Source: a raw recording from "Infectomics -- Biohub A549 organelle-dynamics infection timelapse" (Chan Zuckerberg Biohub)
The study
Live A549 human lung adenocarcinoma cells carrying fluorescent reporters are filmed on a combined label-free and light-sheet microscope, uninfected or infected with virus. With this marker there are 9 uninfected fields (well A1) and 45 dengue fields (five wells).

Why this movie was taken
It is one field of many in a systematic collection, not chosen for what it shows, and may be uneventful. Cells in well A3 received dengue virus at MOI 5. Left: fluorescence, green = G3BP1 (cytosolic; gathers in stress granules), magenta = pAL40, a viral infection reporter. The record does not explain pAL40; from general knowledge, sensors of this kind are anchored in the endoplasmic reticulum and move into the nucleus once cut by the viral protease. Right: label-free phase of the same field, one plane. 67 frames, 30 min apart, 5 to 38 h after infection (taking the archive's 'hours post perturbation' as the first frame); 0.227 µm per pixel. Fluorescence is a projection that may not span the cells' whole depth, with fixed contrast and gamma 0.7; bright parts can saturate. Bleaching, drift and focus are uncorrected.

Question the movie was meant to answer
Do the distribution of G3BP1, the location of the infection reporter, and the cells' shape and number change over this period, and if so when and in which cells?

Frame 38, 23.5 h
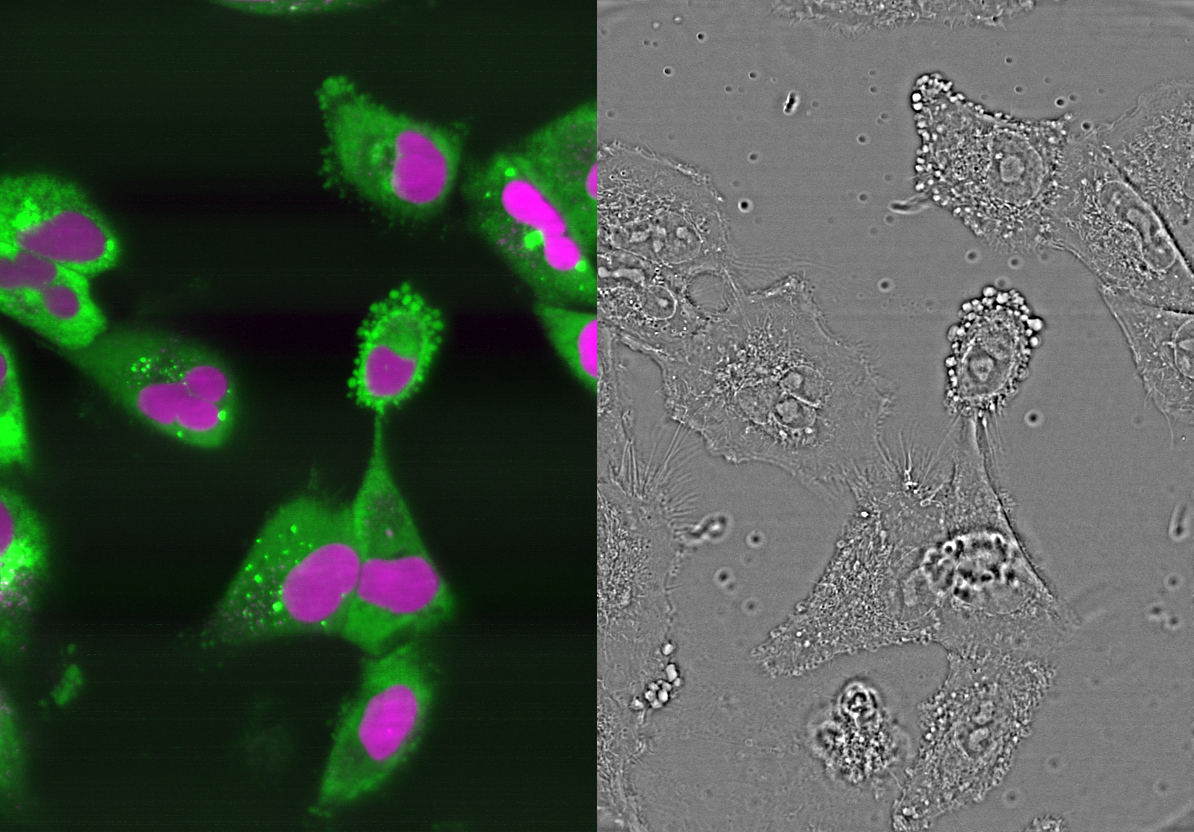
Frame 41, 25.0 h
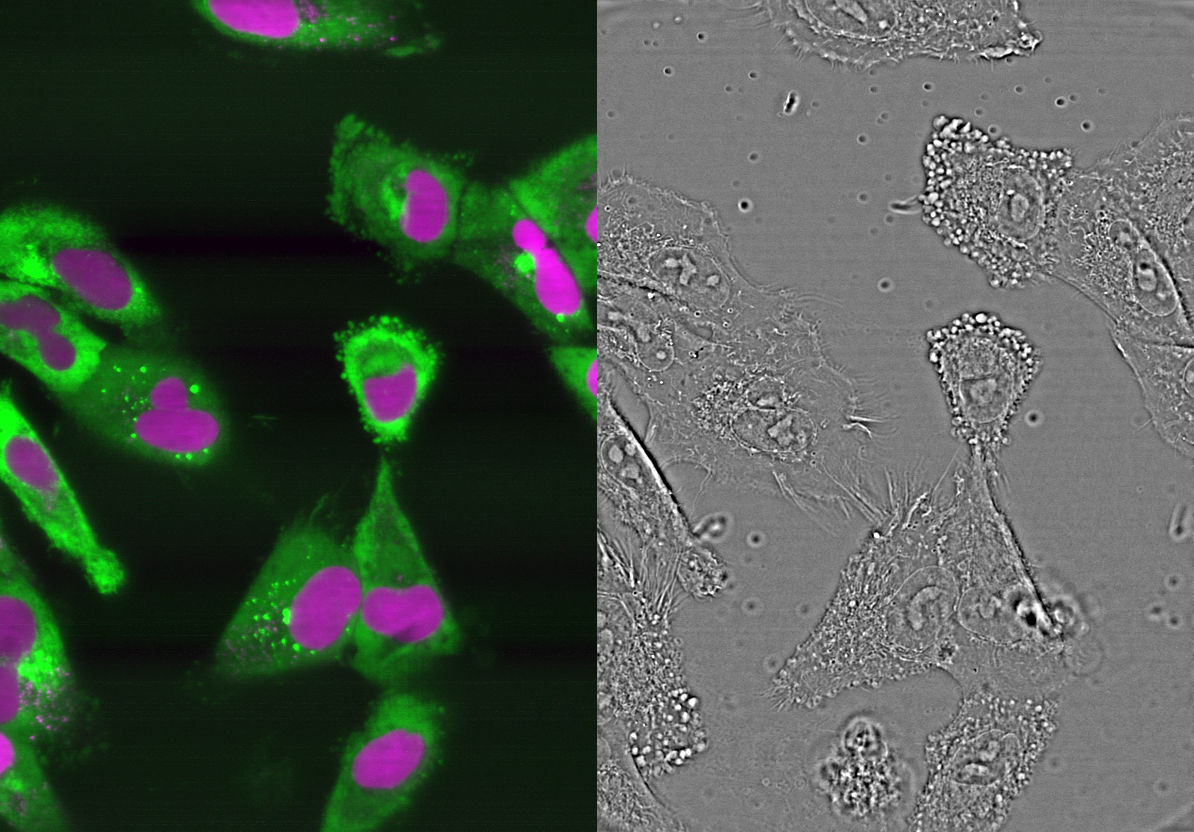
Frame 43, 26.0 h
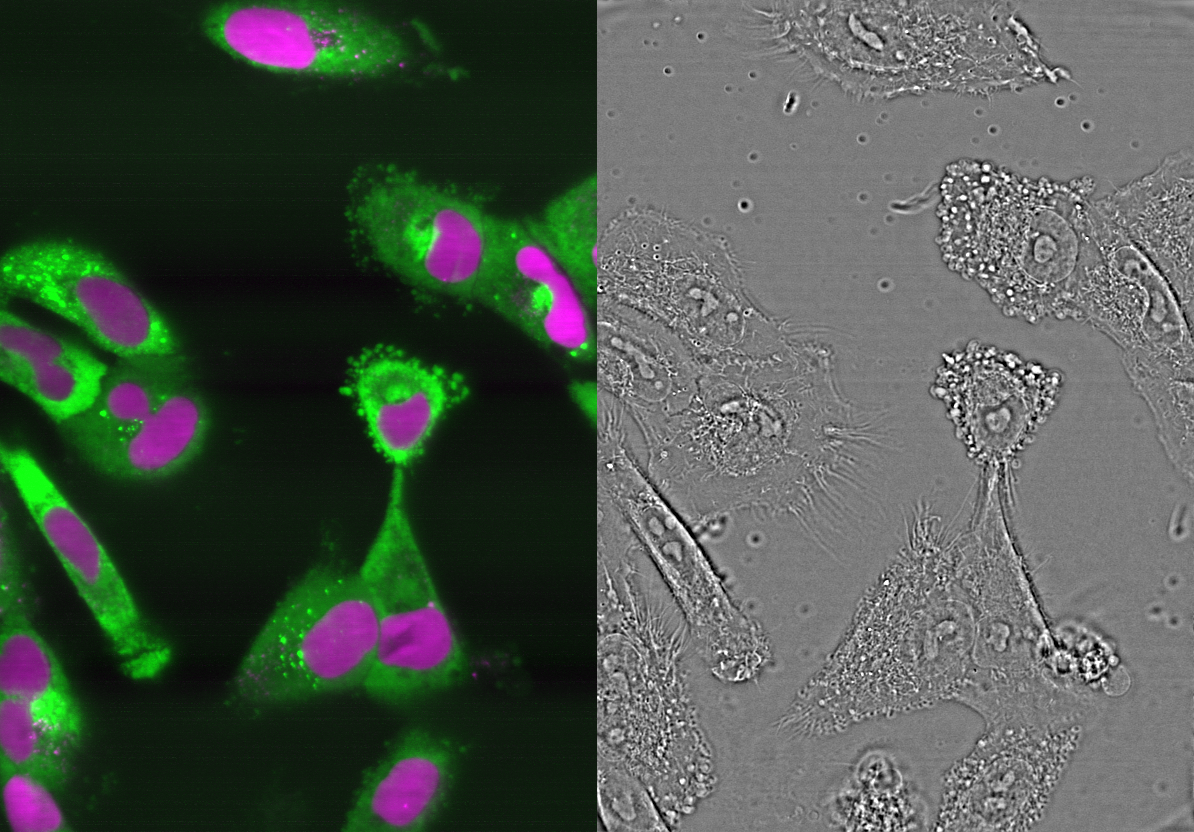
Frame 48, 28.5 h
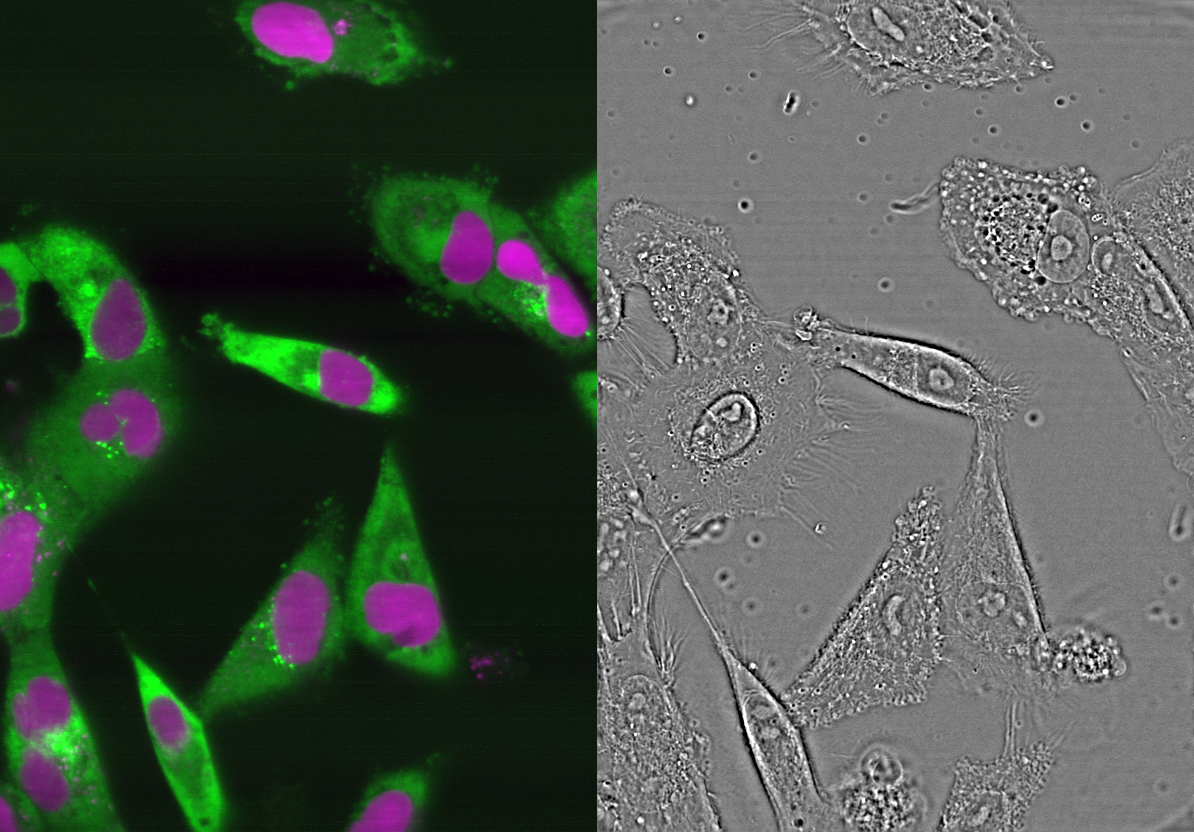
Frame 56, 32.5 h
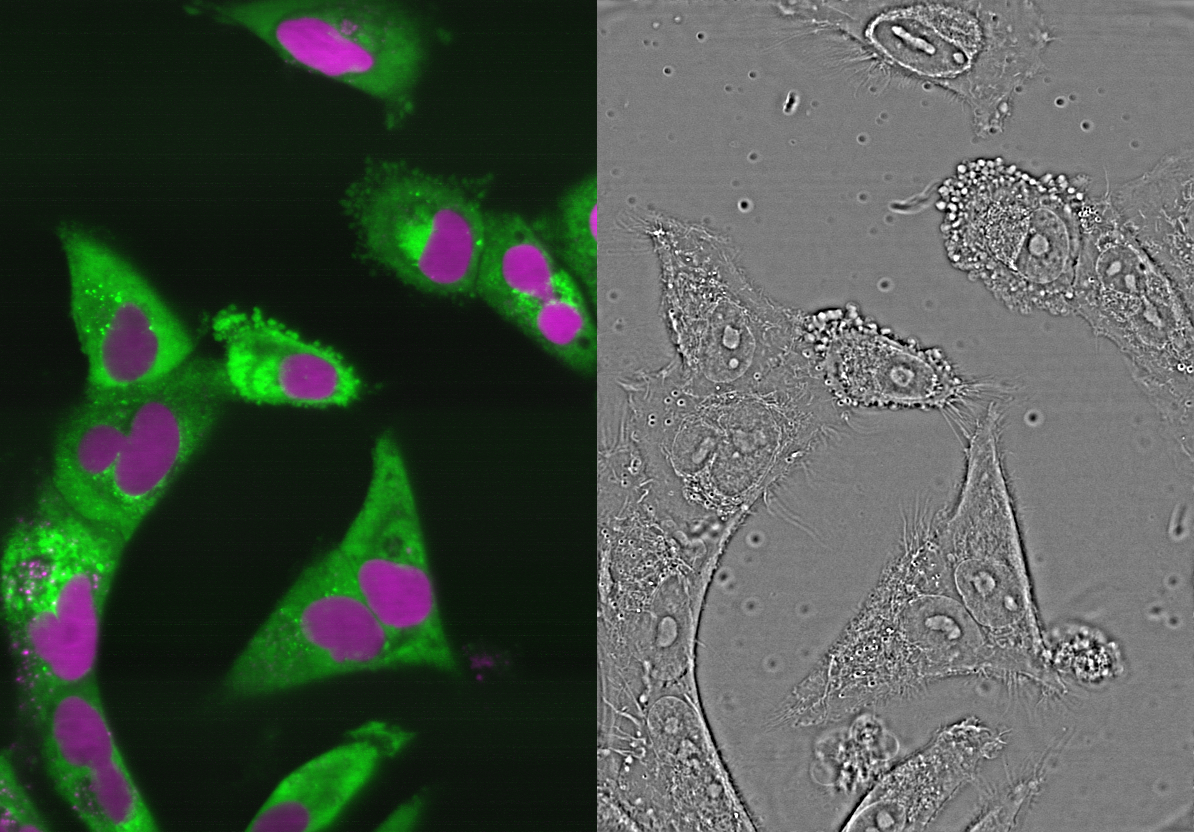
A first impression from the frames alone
An interphase nucleus constricts to an hourglass around a G3BP1 body and ends as two apparently separate bodies without mitotic rounding. Frames show one long pAL40-filled nucleus at 22.5 h, an hourglass at 23.5-25 h with compact G3BP1 at the waist, and two bodies with a G3BP1-filled gap from about 29.5 to 38 h. In the sampled frames the cell stays spread and nuclear pAL40 never disperses, unlike in the mitoses earlier in this field. The notes describe the hourglass but not this outcome. Established knowledge: nuclear division normally needs envelope breakdown and a spindle. Inference: juxtanuclear membranes, a cytoskeletal ring or a large condensate may pinch the nucleus, giving amitotic fission or a neck too thin to see. A second cell overlapping it is the main alternative.

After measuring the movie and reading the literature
A pinched nucleus not seen to split
In one dengue-infected cell a bent nucleus became an hourglass beside a clump of the stress-granule protein G3BP1, but its two halves still looked joined by a thin neck at the end of the film, so it was deformed and not shown to divide.

Decisive tests could not be run: there are no z-slices, no bleaching and no stains, and an attempted infected-versus-uninfected count failed because no one nuclear mask served both conditions.

The first reader saw a real event in one cell. Its bright, pAL40-filled nucleus turns into an hourglass next to a compact G3BP1 body while the cell stays spread. In frames 32-67, each viewed in fluorescence, there is no rounding and the reporter stays nuclear. The cell's genuine mitosis at frames 19-20 rounded it and dispersed the reporter.

The claimed outcome is not supported. Reporter signal bridges the lobes to the last frame. On linearised grey levels the neck falls to 0.49-0.67 of lobe brightness in frames 50-55, recovers to 0.80-0.90 in 60-63, dips to 0.63 at 65 and is 0.80-0.87 in 66-67, where a tapered bridge is plain. Against this, the neck is 0.5-2.2 um wide at its thinnest, close to the resolution, the measure takes the brightest pixel, and the lobes drift apart in brightness by up to 16%. A brief break hidden by blur or overlap in the projection cannot be excluded, but it would need re-fusion.

The waist is not a fixed plane. It lies near the lower end at frame 38 and near the upper end at 39. The upper lobe grows unevenly from 40 to 87 um2 between frames 40 and 49 as the lower goes from 124 to 95, and gains a second nucleolus by frames 50-51, its tail pointing at the neck. I infer that content moved through the waist; rotation could add to the effect.

What shaped it is open. The nucleus was kidney-shaped around an organelle-rich pocket 6-7 h before G3BP1 bodies appeared, nearly convex at frames 33-34, then waisted within an hour of the foci. A second dengue cell, coarsely sampled, looks bean-shaped at frame 36, hourglass with a body at 40, and rounder at 44 while its body is still bright, which argues against simple pinching by the body. A multilobed nucleus in that movie cups a G3BP1-rich zone. Uninfected nuclei are often lobed without such a body.

The record reports nothing on this. The nearest paper opened, in part, is PMC13288479: West Nile and Zika vesicles cluster in a caged, aggresome-like zone on one side of the A549 nucleus. What remains new is the timing in two dengue cells, without a cause. Verdict: real deformation, no amitosis shown.

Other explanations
1. Fission completed around frames 50-55 or 64-65, lobes then touching: about 8%. For: neck 0.49-0.67 at 0.5-2.2 um, which blur could give, and unequal lobe brightness. Against: neck regains 0.80-0.90 and 2.4-3.7 um with a visible bridge at 66-67; needs re-fusion or overlap in projection.
2. Overlapping second cell: under 3%. Against: both lobes come from one continuous outline; no cell boundary between them although one is visible against the left neighbour.
3. Two nuclei since the mitosis at frames 19-20: about 4%. Against: a single smooth envelope in phase at frames 23-30.
4. A missed mitosis: about 1%. The reporter and envelope persist at each 30-min point, whereas the real mitosis dispersed the reporter and rounded the cell.
5. Mechanism, within the connected-nucleus explanation: ordinary nuclear plasticity with G3BP1 collecting passively in the pocket, about 55%; active indentation by the body or surrounding cytoskeleton, about 45%. Not separated by any test here.

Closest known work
Nearest opened: PMC13288479 (passages only): West Nile and Zika viruses in A549 cells and neural progenitors gather replication vesicles on one side of the nucleus at the microtubule-organising centre, aggresome-like and vimentin-caged, with a microtubule cage round them and the nucleus. Same: A549, orthoflavivirus, one-sided juxtanuclear accumulation. Differs: not dengue, marker not G3BP1; passages read do not describe live nuclear necking. Left as new: one or two dengue cells filmed live in which necking and G3BP1 coalescence coincide.
Not opened, search extracts only:
PMC12968617: in dengue and Zika infection vimentin shrinks to a cage-like structure. Differs: no nuclear shape in the extract.
PMC10766649: SUN2 links cytoskeleton and nucleoskeleton in flavivirus replication, dengue included. Differs: no hourglass or fission in the extract.
PMC6613768: Zika changes the distribution of stress-granule proteins. Differs: Zika, no nuclear deformation in the extract.
PMC11394378: amitosis by nuclear budding in polyploid human cells. Differs: here no separation shown.
PMC5371643: review of lobed and other nuclear shapes.

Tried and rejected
Highest relative threshold that splits the nucleus: noisy, it also splits on speckle; replaced by the neck ratio of a check.
Population comparison of solidity and of G3BP1 hot spots in concavities: rejected. Uninfected nuclei had to be found as holes in G3BP1, which also outlined gaps between cells. Red and hole masks on the same dengue movies disagreed (solidity below 0.9 in 17% versus 34% of field_B_2_001001 nuclei). With red masks, hot spots lay in concavities more than the ring share (0.25 vs 0.10; 0.08 vs 0.03; 0.13 vs 0.07; 0.08 vs 0.06); with hole masks they did not (0.02 vs 0.05; 0.07 vs 0.09; 0.06 vs 0.10; 0.00 vs 0.05). Low solidity (below 0.9) was as common or commoner in uninfected movies (0.40, 0.59) than in dengue ones (holes 0.26-0.64), which gives no support to a dengue-specific effect. Nuclei with hot spots were less solid than those without in both conditions, except field_B_1_000002 with red masks (0.932 with, 0.891 without).
A check failed on an import. Two uninfected movies and field_B_3_001000 were not opened (limit of five).

